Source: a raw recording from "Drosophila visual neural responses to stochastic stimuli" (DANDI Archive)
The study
The authors image neurons of the motion-detection circuit in the optic lobe of living fruit flies during visual stimulation. They alter ion channel expression in single cell types to ask how the timing of excitatory and inhibitory inputs bears on the speed tuning of motion detection. Mi4 is an inhibitory medulla input to the direction-selective T4 cells.

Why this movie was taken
It is one of many recordings collected to measure response dynamics of individual cell types, with and without manipulation. This is a control female (Mi4_GC6f), no manipulation listed; other flies in the set carry RNAi against the calcium channel cacophony in Mi4. One panel: two-photon fluorescence (930 nm) of GCaMP6f in Mi4, brighter when calcium rises. The clip runs 0 to 59.69 s in 195 frames, each averaging 4 raw frames (about 0.31 s), so faster changes are blurred. Times assume 13 Hz; the file's series header says 3 Hz, taken to be an error. The session used visual stimuli, but what was shown during this clip, and when, is not stored. Frames appear already motion-corrected (possible black margins or jumps), are lightly smoothed, enlarged 2x and shown at fixed contrast. Stripes or uniform flicker are probably stray stimulus light. No bleaching correction; scale not recorded; orientation may be rotated or mirrored. The excerpt was not chosen for its content and may be uneventful.

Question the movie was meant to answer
How does calcium in Mi4 neurons of an unmanipulated fly vary over time and across the imaged field during a visual-stimulus session?

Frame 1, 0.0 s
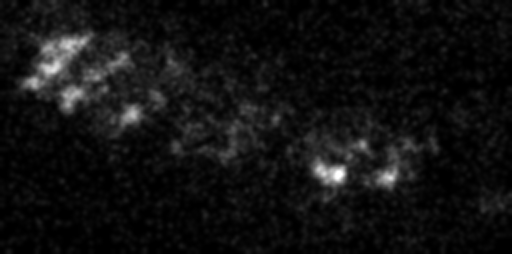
Mi4 neurons are columnar cells of the fly medulla, about one per visual column, so neighbouring cells sample neighbouring points in space. From other work, they depolarise to brightening, fairly slowly and with a sustained component. Their arbors span several medulla layers and release GABA onto T4 dendrites in layer M10. There Mi4 inhibition arrives on the side a null-direction stimulus reaches first, so its slow time course helps veto that motion and set T4's speed tuning. Voltage-gated channels such as cacophony admit calcium as Mi4 depolarises, and GCaMP6f reports that calcium with its own lag. This unmanipulated fly gives the baseline for the knockdowns.

At the start, calcium signal is uneven across the Mi4 neurites: one end of the band holds elongated, partly parallel processes with several separate swellings, the other holds two compact, very bright clusters, and the stretch between is dim. The discrete patches are probably arbors or terminals of individual columns, though I cannot assign layers or separate cells here. A single frame cannot tell higher calcium from more indicator, denser neurite or better focus, so whether these cells are resting or already responding must come from how each patch changes.

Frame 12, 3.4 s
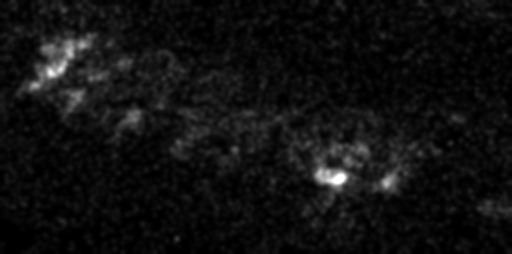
Calcium in the Mi4 processes at the elongated end of the band is falling, after a small rise at about 0.6 to 1.2 s. The swellings beside the main process begin to weaken by about 1.5 to 1.8 s and the thin parallel process by 2.8 s, while the large process holds until 2.8 s and then loses about a third of its signal by 3.4 s. At the other end, the brightest cluster only dips and returns, partly because its core is at the display ceiling, but its neighbour drops by about a third near 2.8 s. Most arbors therefore fall within about a second and a half, with the cluster as the exception.

Stray stimulus light in the dark background turns unsteady at about 2 s, so the display probably changed as calcium began to fall. A shared loss of excitatory drive, or added inhibition, would close calcium channels and let pumps clear calcium, with columns viewing different points joining at slightly different times. The main process drops within about 0.6 s, near what GCaMP6f can follow, so its speed does not show how quickly the input waned. A slight focus shift could add to the fall, and one coincidence with the display does not prove a visual response.

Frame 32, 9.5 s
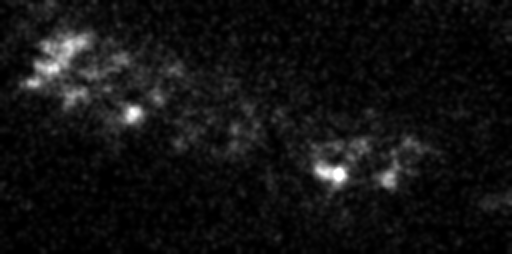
Calcium in the Mi4 arbors at the elongated end bottoms out and then climbs again. The main process is at its lowest from about 4 to 6.5 s, at roughly half its 2.8 s level, begins to recover by about 7.4 s and is clearly brighter at 8.3 to 8.6 s. The compact, bouton-like patch beside it moves first, stepping up by 6.2 s, then strengthening from 8.0 s to 9.5 s. At the far end, the neighbour of the brightest cluster more than doubles between 5 and 7.4 s. This recovery rules out bleaching as the main cause of the earlier fall.

Stray stimulus light becomes steady at about 6.5 s, just as the recovery gets under way, so renewed drive from the display is a reasonable cause. In Mi4, excitation is known to come partly from L5 [PMC5435463]; depolarisation would reopen calcium channels until entry outpaces clearance. The brightest cluster peaks at 7.1 to 7.4 s and is weaker at 8.6 s, while the patch is still rising, so a uniform change in excitation cannot explain both. The patch also becomes rounder and sharper, so a focus shift may exaggerate its rise.

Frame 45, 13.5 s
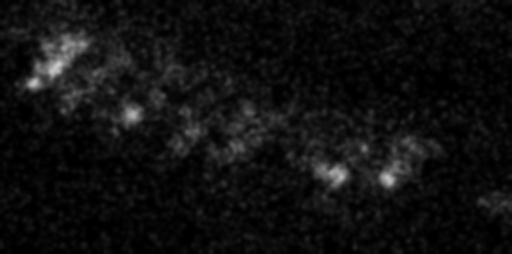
Calcium in the recovered Mi4 process stays high for about 3 s, as expected if calcium entry keeps balancing extrusion under maintained depolarisation, and then starts down again. It remains fairly bright through 12.9 s and dims by 13.5 s. The thin parallel process and the swelling beside the main process leave their 11.5 s level earlier, by about 12.5 s. The compact patch does not share a steady plateau: it weakens by 10.2 to 10.5 s, rebounds by 12.6 s and dims again.

At the other end, the brightest cluster declines from about 11.7 s and drops further by 13.5 s; its neighbour also loses about a quarter of its 11.1 s peak. The dim middle arbors beside the patch instead gain briefly near 12.6 to 12.9 s. Stray stimulus light turns unsteady at about 12.3 s, so the fall again begins close to a probable change in the display. Waning excitation or added inhibition would close calcium channels and let pumps lower calcium in most columns. The last drop comes within about 0.6 s and blurs fine branches of the main process, so tissue movement out of focus probably adds to it.

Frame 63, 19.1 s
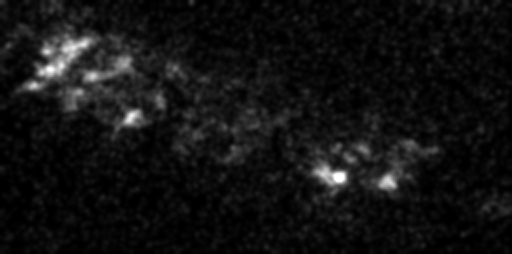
Calcium in the main Mi4 process completes a second fall and recovery: it is lowest near 15.1 to 15.7 s, at about half its plateau level, partly restored by 16.3 to 17.2 s, and bright at 18.2 to 19.1 s. Stray stimulus light is unsteady until about 16.6 s and then settles, so for a second time calcium is low while the background light fluctuates and recovers as it steadies. Two such cycles about 10 s apart make a repeating stimulus a likely cause, with excitatory drive withdrawn or opposed and then restored.

Columns still differ. The compact patch stays near its usual level at 15 s, and the brightest far cluster is already up at 15.4 s, when the main process is weakest, which argues against a shared change in excitation light.

The late rise is partly uncertain. After 17.2 s the main process, the compact patch and the far cluster all brighten and sharpen within about 1 s, while the middle arbors do not, and the thin parallel process reappears as a distinct branch by 19.1 s. Tissue returning to focus probably contributes.

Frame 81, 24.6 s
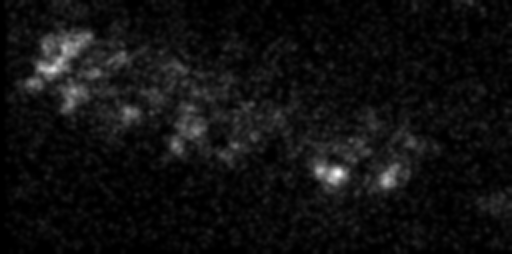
Calcium probably rises in a pair of Mi4 arbors in the middle stretch, next to the compact patch, while it falls in several others. The pair is faint through 21.8 s, stands out by 22.8 s and has about doubled by 24.0 s, still visible at 24.6 s. Over the same seconds the patch, after a peak at 22.8 s, loses more than half its signal, the main process loses about a fifth, and the neighbour of the brightest far cluster falls from 22.2 to 23.4 s. Stray stimulus light is unsteady again from about 22.2 s, so the display probably pushes these columns in opposite directions, with calcium entry winning in the pair and extrusion winning elsewhere. Tilting tissue could also bring the pair into focus.

The patch's peak itself is less trustworthy: it comes with several neighbouring swellings and the far bright cluster, all sharper, and its weak moment at 24.6 s coincides with a motion-correction margin. Movement probably drives part of this. The thin parallel process also loses definition within about 1 s. The main process stays comparatively bright, so this third fall is shallower than the earlier two.

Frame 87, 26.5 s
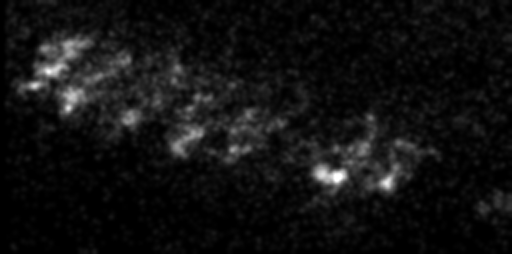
Calcium in the middle Mi4 arbor pair climbs to a new high, while the main process stays at its reduced level. The pair almost fades in one blurred moment at 25.2 s, then returns by 25.8 s and at 26.2 to 26.5 s is about 40% brighter than at 24.6 s. The swelling beside the main process gains by about half over these two seconds. Stray stimulus light is still strongly unsteady, so these columns may be receiving extra depolarising drive from the display while the main process's column is held down. Calcium channels would then be opening in one set of arbors as extrusion keeps calcium low in another.

Focus limits this reading. The pair's brief loss comes with blur and its gain with sharper edges. The thin parallel process appears, blurs and reappears by 26.2 s, and fine branches emerge around the far clusters at 26.5 s, as expected if neurites are coming into focus. Against that trend, the upper part of the main process dims and breaks into separate swellings by 26.5 s. Tilt or sideways movement could produce such opposite changes, but so could different inputs to different columns.

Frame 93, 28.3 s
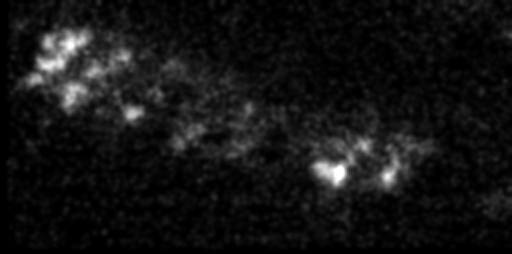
Calcium probably falls in the middle Mi4 arbors while it rises in the main process and compact patch at the elongated end. The middle pair stays distinct through 27.1 s, weakens from 27.4 s and has lost about 40% by 28.3 s, even though the main process is sharp at 28.0 s. The main process and patch are weakest near 27.1 s, then climb over about a second, the main process by more than half. The neighbour of the brightest far cluster brightens at 27.7 s and the cluster itself ends broader and brighter, so neither bleaching nor a uniform light change explains this.

Stray stimulus light, unsteady until about 26.8 s, is steady through this exchange. A change in the display may therefore have withdrawn drive from the middle columns, where extrusion then wins, and restored it to the others, where calcium channels reopen. If so, GABA release onto T4 would shift too, though release is not measured here. A simple tilt should not raise both ends and lower the middle, but depth movement through a curved layer could, and the neurites do shift slightly.

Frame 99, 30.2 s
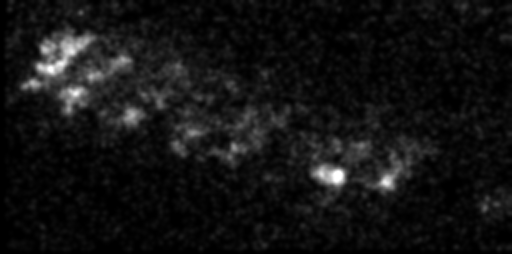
Calcium in the main Mi4 process peaks at about 28.6 to 29.2 s, its strongest level so far, then eases by roughly a sixth by 30.2 s. Stray stimulus light is steady throughout, and the far bright cluster also stays strong, so these columns probably keep enough depolarising drive for calcium entry nearly to balance extrusion. The cluster could instead simply carry more indicator.

The compact patch is weak and diffuse at 29.2 s and recovers only partly. That is compatible with a brief calcium rise being cleared, but the middle arbors also blur at 29.2 s and the thin parallel process switches between a continuous strand and separate swellings, so tissue movement probably contributes.

The middle arbor pair remains at about half its 27.1 s level through 29.8 s and regains only a little by 30.2 s, while the main process stays bright. Its outline is clearer at moments, but its signal is not restored, so the exchange between the middle and the two ends outlasts single sharp or blurred frames.

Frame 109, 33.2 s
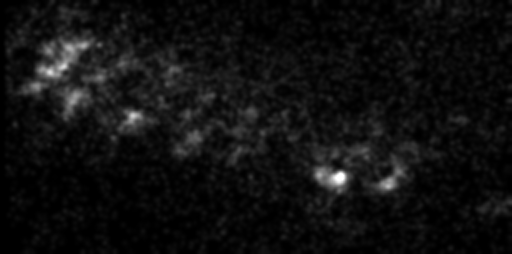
Calcium probably falls across the neurites at the elongated end, in a slow phase and then a faster one. The thin parallel process and the swelling beside the main process weaken from about 31.1 s. The thin process remains faint at 32.6 s, although its neighbours are sharp then, so simple blur explains this fade poorly. The main process holds until about 32.6 s, then loses roughly a third by 33.2 s. The compact patch lags, building from a diffuse low at 30.8 s to a peak near 32.3 to 32.6 s, then dropping by about a quarter in the same last half second.

Stray stimulus light turns unsteady at about 32.3 s, just before the fast phase, so a change in the display probably removes excitatory drive or adds inhibition, letting extrusion lower calcium in these columns together. The slow phase begins before that and needs another cause, such as adaptation or drift in depth. The brightest far cluster weakens only modestly by 33.2 s, though its saturated core hides part of any loss, and its neighbour falls. Tilt could still dim one end, and the middle arbors also end fainter.

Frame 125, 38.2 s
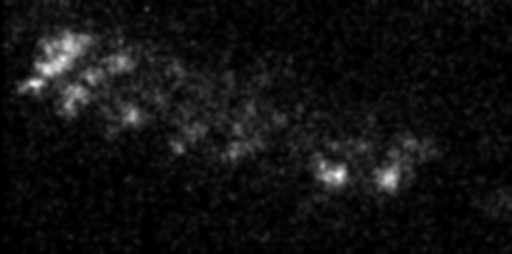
Calcium in the main Mi4 process and the compact patch continues its decline and then recovers. The main process regains only a little at 34.2 s, sinks to a low at about 35.1 to 36.9 s, near half its 32 s level, and climbs to a strong signal by 38.2 s. The patch is lowest at 36.0 to 36.6 s and recovers only partly. Stray stimulus light is unsteady from 33 s to about 37 s and steady afterwards, and the main process turns upward at 37.2 s. Excitatory drive was probably reduced or opposed during this epoch and then restored, with extrusion and calcium entry dominating in turn.

Focus can still modify the picture. A middle arbor toward the far clusters stands out at 36.6 s, when the patch is weakest, but soon fades, and the thin parallel process returns as distinct swellings by 38.2 s. The brightest far cluster peaks at 37.2 s, then dims as its neighbour broadens and brightens. These opposite changes argue against a uniform light change; separate columnar inputs and tissue movement could each produce them.

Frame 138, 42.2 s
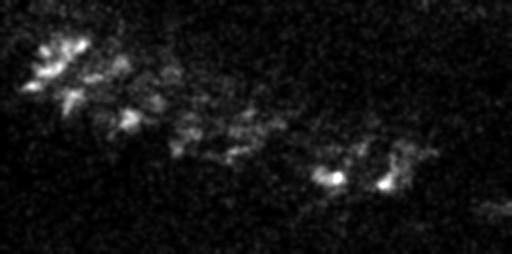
Calcium in the compact patch probably completes the recovery that was only partial at 38.2 s. It builds over about 3 s, is distinct by 39.4 s and is strong at 41.5 to 42.2 s. Because this gain runs through both blurrier and sharper moments, a single focus jump explains it poorly. The patch's column may have regained depolarising drive, with calcium entry outpacing extrusion, although slow drift in depth remains possible.

The main process keeps the high signal it regained, as expected if entry balances extrusion. Only its upper part dims at 40.0 s, together with the middle arbors, and both return by 40.9 s, so movement could account for that dip.

At the far end, the brightest cluster is strongest near 38.8 to 39.4 s and weaker at 40.9 s, when its neighbour brightens; by 42.2 s both are bright. Separate columnar inputs could do this, but fine branches sharpen throughout the band at 42.2 s, so better focus probably inflates the final brightness.

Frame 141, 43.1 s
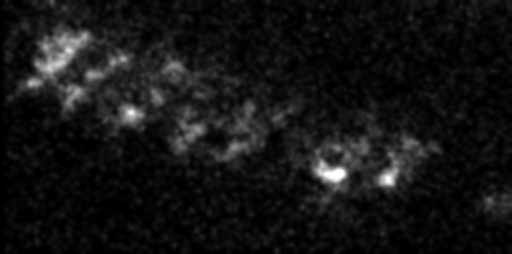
Calcium in the main Mi4 process holds about level over this second while its outline reshapes. Its upper swelling loses its sharp peak by 42.5 s, a lower one stands out at 42.8 s, and the process ends more mottled at 43.1 s with nearly the same total signal. Redistribution without net loss fits different neurites entering the focal plane better than calcium clearance, and supports my suspicion that focus inflated the sharp brightness at 42.2 s. Stray stimulus light is only just becoming unsteady, so any response to a change in the display may not have developed.

The compact patch changes outline but stays strong, so its recovery outlasts that sharp moment and is more likely to include sustained calcium entry.

The brightest far cluster gains signal by 43.1 s, while its neighbour dips slightly at 42.5 s and returns. That argues against bleaching or a uniform light loss. Extra depolarising drive in that column is possible, but a thin loop of neurites appears above the cluster in the same frame, so better local focus probably contributes.

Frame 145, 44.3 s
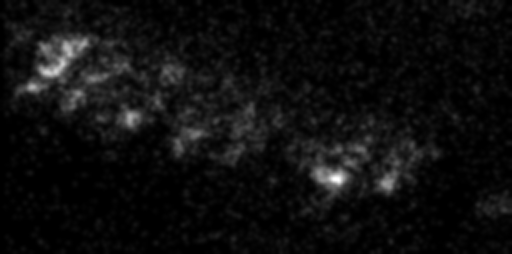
Calcium probably falls in most Mi4 arbors over this second. The compact patch weakens by about a third at 43.4 s, partly rebounds at 43.7 s and stays low at 44.0 to 44.3 s. The main process drops by about a quarter at 43.4 s and regains only part of it, although it ends as a sharp fork. The swelling beside it and the middle arbors also end fainter, the middle arbors blurring after 43.7 s.

Stray stimulus light is unsteady by now, so reduced excitatory drive or added inhibition from a change in the display could close calcium channels and let extrusion win in several columns at once. The patch's recovery therefore did not last into this epoch. The repeated reshaping of the neurites shows that the focal plane shifts too, and it probably shapes the frame-to-frame rebounds. The loop above the brightest far cluster is already gone by 43.4 s, supporting a brief focus effect there. That cluster is strong again at 43.7 to 44.0 s, and it and its neighbour dim clearly only at 44.3 s, too late to call a lasting decline.

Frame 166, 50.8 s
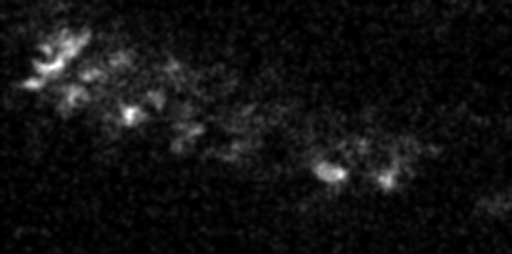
Calcium in the main Mi4 process goes through another fall and recovery, probably driven by the display. It weakens to a blurred low at about 46.2 to 47.4 s, begins to return by 47.7 s and stays bright from 48.3 to 50.8 s. Stray stimulus light is unsteady until about 47 s and then steady, so the process is again low during fluctuating light and high during steady light, as expected if excitatory drive is reduced or opposed, then restored. Blur at the low means focus probably deepens it, but the maintained level afterwards outlasts any single sharp moment.

Other columns keep different timing. The brightest far cluster is lowest at 45.5 s, already recovering at 46.5 s and strongest at 47.4 s. The middle arbors persist through the low, then fade as the main process recovers. The compact patch brightens strongly only at 50.5 to 50.8 s, too late to call sustained.

Lows near 5, 15, 26, 36 and now 46.5 s recur about every 10 s, and each falls in or at the end of an unsteady-light epoch. The low near 26 s was shallower than the others. Slow tissue movement set off by the same stimulus could add to them.

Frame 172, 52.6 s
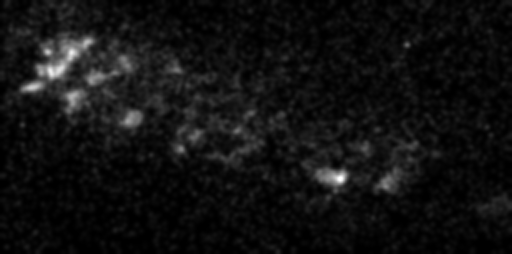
Calcium in the compact Mi4 patch probably falls, while the main process keeps the high level it regained at 48.6 s. The patch stays strong to 51.4 s, weakens unevenly and is clearly dim by 52.6 s, although it is compact and well defined then and the main process is sharp. Simple blur therefore explains the loss poorly. Its column may have lost depolarising drive, closing calcium channels so that extrusion wins. A fall over about a second is slow enough for GCaMP6f to follow, but a neurite running out from the patch at 52.0 s and gone by 52.6 s shows that the focal plane also shifts.

The main process's few seconds of maintained signal would fit balanced calcium entry and extrusion. The middle arbors beside the patch fade after 51.1 s, as those farther along brighten at 51.7 to 52.0 s, too briefly to separate from movement. The brightest far cluster dips at 52.3 s and returns at once, whereas its neighbour ends dimmer.

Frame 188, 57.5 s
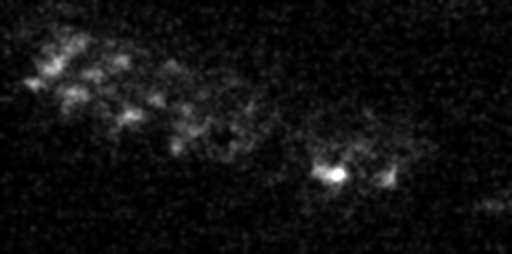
Calcium in the main Mi4 process and the compact patch falls and begins to recover again, while the middle arbor pair beside the patch does the reverse. The main process weakens from 52.9 s to a diffuse low from about 55 to 57 s and has only begun to rise at 57.5 s. The patch fades over the same seconds, then rebounds from 57.2 s. The middle pair gains unevenly from about 53 s, is strongest at 55.7 to 57.2 s and wanes as the patch returns.

Stray stimulus light is unsteady from about 52 s, fades to smaller fluctuations and is quiet by about 57 s. This low comes about 10 s after the last and again follows the onset of unsteady light, strengthening the case for a repeating stimulus. The middle pair also stood out during the 26 and 46.5 s lows, so some columns may be driven in opposite phase, with calcium entry and extrusion dominating in turn. Stimulus-locked depth movement could mimic this, since the main process blurs at its low. The brightest far cluster sinks to about half its 52.6 to 57.5 s range, its weakest of the clip, near 54.5 to 55.5 s; it recovers from 56.0 s and ends strong, so bleaching or uniform light loss is not responsible.

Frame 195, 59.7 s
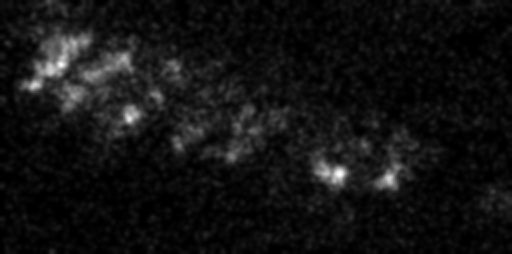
Calcium in the main Mi4 process is recovering from its 55 to 57 s low: the process is stronger by 57.8 s and stays above its 57.5 s level for most of the interval, dimming briefly at 59.4 s. Stray stimulus light is steady, so this repeats the pattern of recovery once the light settles, with renewed depolarising drive probably reopening calcium channels until entry catches up with extrusion. The middle pair beside the compact patch ends fainter, which fits the exchange I proposed, but arbors farther along become clearer at 59.4 to 59.7 s, so the middle columns do not behave as one group.

The patch and the brightest far cluster are weak and diffuse together at 58.5 s. The patch rebounds by 59.1 s, the cluster only at 59.4 s, before weakening again as its neighbour brightens. Movement probably causes much of this, as the thin parallel process changes from separate swellings to a strand.

Over the minute, calcium in the main process was about a third lower during each of six unsteady-light epochs than in the steady ones that followed, so the roughly 10 s recurrence is probably stimulus-driven. What was displayed is still unknown.

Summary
Mi4 neurons carry brightening signals, one cell per visual column, and from other work release GABA onto T4 dendrites, where their slow, sustained inhibition helps set speed tuning. Depolarisation opens calcium channels, and extrusion lowers calcium when drive wanes; GCaMP6f reports the balance.

Here, the main process at the elongated end weakened and recovered six times, with lows near 5, 15, 26, 36, 46.5 and 56 s; the 26 s low was shallow. The thin process, the swelling, the patch and, at the far end, the neighbour of the brightest cluster mostly rose and fell with it, with lags of up to a second or two. Each fall accompanied an epoch of about 5 s when stray stimulus light fluctuated (from about 2, 12, 22, 32, 42 and 52 s), and each recovery began as the light steadied. The middle pair beside the patch often did the reverse; it was faint at first and its average level almost doubled after about 22 s. The brightest far cluster followed the cycle weakly and averaged about a quarter lower in the last 10 s than the first. Neurites blurred and sharpened repeatedly, so movement probably shaped many single-frame changes.

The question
Calcium in most of the field probably varies with a repeating visual stimulus of about 10 s. Signal in the main process was about a third lower late in the unsteady-light epochs than in the steady ones, in all six cycles, and its pattern of branches was nearly unchanged, so fading out of focus is unlikely to be the main cause. A second control fly, recorded over the same stretch of its session, shows the same background fluctuations frame by frame (correlation 0.88) and the same cycle of fluorescence (0.81), which unrelated movement or spontaneous activity would not produce. Across the field the response is uneven: strong at the elongated end and in the far neighbour, weak in most middle arbors and the brightest cluster, and often reversed in the middle pair. The opposite changes exclude bleaching, uniform excitation change or added stray light as the sole cause. What was displayed is not known, and movement evoked by the stimulus remains a rival for part of the signal.

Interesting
First, Mi4 calcium falls while the light fluctuates and recovers while it is steady, although average stray light hardly differs. Fluctuating contrast might recruit inhibition of Mi4 or of its inputs such as L5, or the steady interval might supply sustained drive. I have fairly high confidence in the timing and low confidence in the mechanism; the absolute times depend on the assumed frame rate. Aligning to the stimulus record, adding darkness trials and a calcium-insensitive red marker, would test this.

Second, the middle pair was brighter in the unsteady-light epochs of four of the six cycles, standing out near 27, 47 and 56 s. Its columns might view a differently lit part of the display or be inhibited in the opposite phase through the circuit. Confidence is low to moderate, because depth movement through a curved layer could mimic it and its lasting gain may be slow drift. Volumetric imaging with receptive-field mapping, then GABA-receptor block, would test it.

Third, the brightest far cluster stayed bright but followed the cycle weakly. It might have high resting calcium, and so tonic GABA release, or more indicator or membrane, and its core reaches the display ceiling, which hides some change. Confidence is high in the weak cycle, low in its cause. Ratiometric or lifetime calcium imaging, compared with cacophony knockdown, would help.

